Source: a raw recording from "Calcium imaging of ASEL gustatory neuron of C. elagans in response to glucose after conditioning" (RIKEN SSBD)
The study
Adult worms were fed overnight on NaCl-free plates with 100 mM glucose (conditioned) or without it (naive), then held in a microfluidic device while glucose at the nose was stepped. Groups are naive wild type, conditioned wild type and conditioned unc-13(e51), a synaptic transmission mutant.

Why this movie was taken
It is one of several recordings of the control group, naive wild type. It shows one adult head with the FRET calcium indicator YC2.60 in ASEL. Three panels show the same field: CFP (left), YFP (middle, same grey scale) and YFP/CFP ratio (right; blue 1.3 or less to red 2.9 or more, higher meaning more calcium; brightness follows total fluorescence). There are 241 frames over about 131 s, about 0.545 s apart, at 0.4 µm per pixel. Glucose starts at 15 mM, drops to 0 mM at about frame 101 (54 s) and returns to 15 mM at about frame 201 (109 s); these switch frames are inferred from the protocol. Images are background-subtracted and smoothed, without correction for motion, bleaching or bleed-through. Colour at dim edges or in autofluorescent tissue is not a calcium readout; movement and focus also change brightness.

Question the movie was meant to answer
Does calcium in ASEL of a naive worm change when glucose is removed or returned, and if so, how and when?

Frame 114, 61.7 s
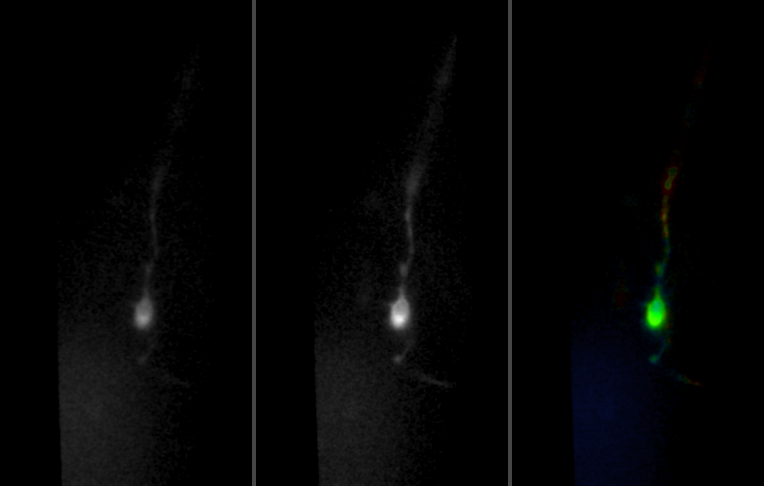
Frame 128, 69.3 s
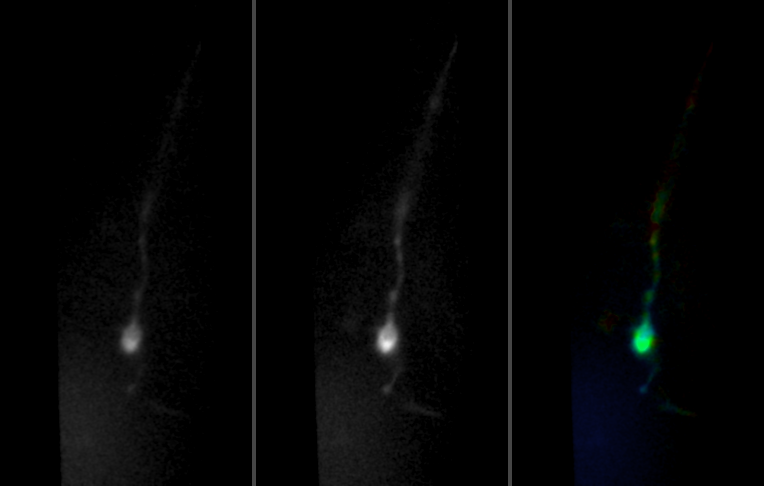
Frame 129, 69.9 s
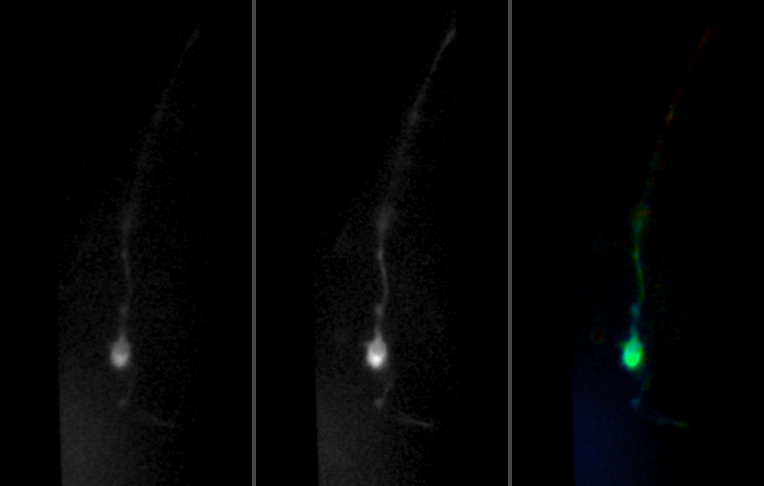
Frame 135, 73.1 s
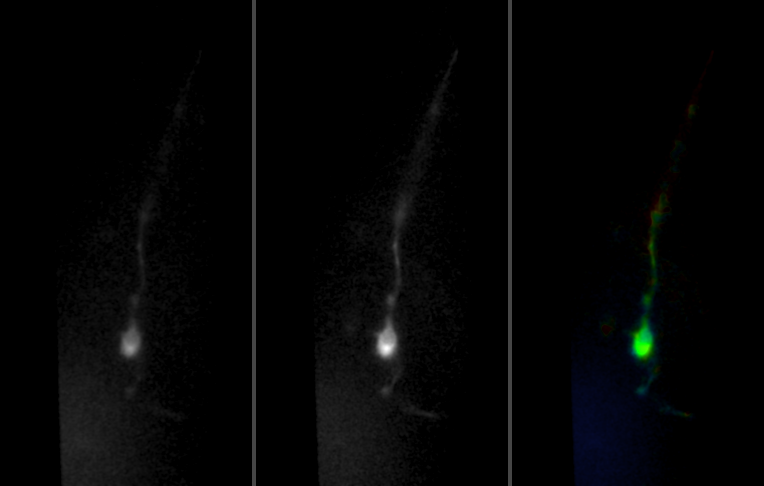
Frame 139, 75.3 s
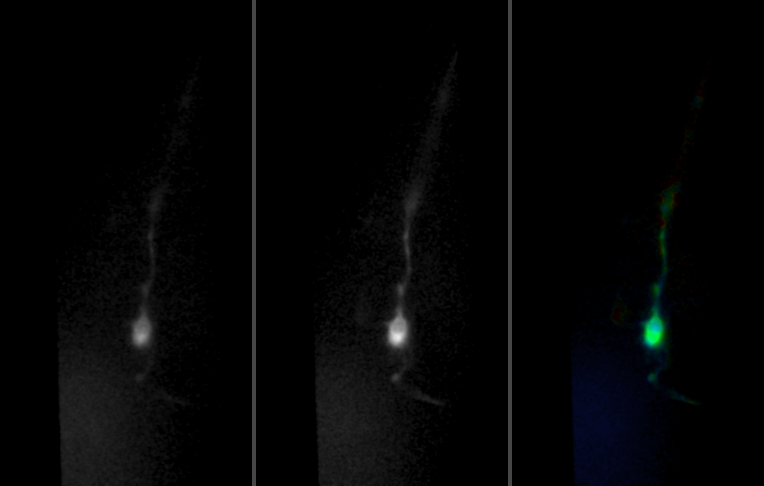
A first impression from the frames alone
ASEL, an ON cell for salt, shows a prolonged OFF-type calcium rise at glucose removal. Seen: after lying flat near 1.55, the soma ratio starts to rise at 55.1 s. It reaches about 2.2 by 57 s, holds for about 5 s and takes about 25 s to fall to 1.75, while the other transients cover a similar fall in 5 to 8 s. The head is still at onset. Established: ASEL is known to be excited by NaCl increases. Supplied with the notes: three other naive worms rise at the same moment. Inference: glucose loss may excite ASEL directly, or release it from a tonic glucose-dependent brake. A mundane cause is possible: if the glucose-free solution has slightly more salt or a different osmolarity, an ordinary salt ON response could look the same. A flow artefact is also possible.

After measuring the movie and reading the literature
Glucose removal raises calcium in taste neuron ASEL
When glucose was taken away from the worm's nose, calcium in the salt-sensing taste neuron ASEL rose within about two seconds in six of the seven worms measured, a result that the source paper has already published.

The tests that would prove glucose itself is the trigger cannot be run here: there is no buffer-to-buffer or glycerol switch and no dye timing. One apparent unc-13 movie also fails to respond on time. What follows is therefore a firm observation with an inferred cause.

ASEL is best known as a neuron excited when salt rises. The first reader saw its calcium rise when glucose was removed. In the main movie this is correct: the ratio goes from 1.575 to 2.28, starting one frame after the inferred switch, with CFP falling as YFP rises and the head still. Dendrite and axonal bead rise too while the gut does not, and no soma pixel saturates. The movies are single-plane recordings shown smoothed and background-subtracted; a 0.9-2.5 px blur per frame cannot create a time-locked reciprocal change. Excerpting of the still frames did not produce it either, since all 241 frames were measured.

This worm alone would not prove a response. Its step is no larger than one of its earlier ones in absolute terms, its later transient is bigger, its low-glucose average is only 1.02 times the earlier average, and nothing falls when glucose returns. The case rests on alignment: 6 of 7 movies rise at the switch, including 4 of 4 naive worms, although naive 13 is marginal. Random switch times do not reproduce the naive average (p = 5e-6), even without the main worm or without naive 13. The exception, apparently unc-13 number 5, dips and rises late. In two naive movies a looser tissue mask also rose, so the optical control there is weaker.

The slow decay, with a half-fall of 16.9 s against 3.3-7.1 s for four other transients, is seen in this one worm.

The source paper, PMC10503759, reports the finding in its abstract and describes it in Fig 2C and 2D: ASEL but not ASER responds, calcium stays high while glucose is low, and unc-13 mutants respond as wild type. It also discusses the opposite polarity of salt and glucose.

On mechanism, a salt mismatch is unlikely: both solutions share one buffer, and the paper cites little Na+ response in ASEL of NaCl-free worms. A glycerol step is less easily dismissed, because glycerol set the osmolarity. The unc-13 result argues against fast synaptic input, but neuropeptides remain open in the paper, and ASEL's response to benzaldehyde removal depends on AWC. Direct sensing and release from a brake are not separated.

Verdict: real, repeated and already published.

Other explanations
1. Salt mismatch with an ordinary salt ON response, about 3%. Both solutions share one buffer, and the paper cites little or no Na+ response in ASEL of NaCl-free worms. Conductivity was not measured. 
2. Glycerol step, about 9%. Osmolarity was set to 350 mOsm with glycerol, so removing 15 mM glucose probably adds about 15 mM glycerol (inference). No control was found in the passages read; matched osmolarity argues only against an osmotic response. 
3. Flow or pressure artefact, about 4%. Against: still head and no gut step in the main movie; published absence of an ASER response. Not directly controlled. 
4. Chance spontaneous transient: not excluded for the main worm alone; under 1% for the group. 
5. Peptide relay from another sensory neuron, 15-20%, compatible with glucose as the cause. Precedent: ASEL's benzaldehyde-removal response depends on AWC. 
6. Optical or display artefact, under 1% for the main movie. Against: reciprocal CFP/YFP, no saturation. In other movies some YFP pixels saturate after the switch (13.7% naive 4, 2.7% conditioned 2, 5.8% unc-13 12), which would reduce the rise, not create it.

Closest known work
Nearest: PMC10503759 (opened): the same experiment and very probably the same recordings; reports the rise at glucose removal, its persistence and the unc-13 test. What is left as new: only the slower decay than the same worm's other transients (one worm), which I did not see discussed in the passages read. 
PMC4577979 (opened at ASEL passages): ASEL responds to benzaldehyde removal, dependent on AWC. Same: an OFF response in ASEL. Different: an odour, and secondary. 
PMC6401061 (opened at selected passages): all-or-none ASEL depolarisation that lasts during a NaCl increase. Same cell and sustained response; different stimulus and direction. 
PMC6333676 (not opened, abstract only): ASEL/ASER switch for NaCl.

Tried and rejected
Rejected for the main movie: movement at onset, a global optical step, focus or bleaching, saturation, and colour-map error (hue against YFP/CFP -0.995). Chance timing rejected across worms, also without the main worm and without naive 13. 
Not clean: a looser background-tissue mask changed by 3% or less in 5 of 7 movies, but rose with the neuron in naive 1 (1.28 to 1.52) and naive 13 (1.04 to 1.11); I did not establish whether the mask caught neurite or halo, so those two have a weaker optical control. 
A fall at glucose return is absent in the main worm, absent in the apparent unc-13 5, small in naive 4, 1 and 13 (-0.24, -0.18, -0.14) and large in conditioned 2 and unc-13 12 (-1.20, -1.34). 
Searches found no other ASEL sugar or glycerol response. An attempt to view the unopened folder failed.

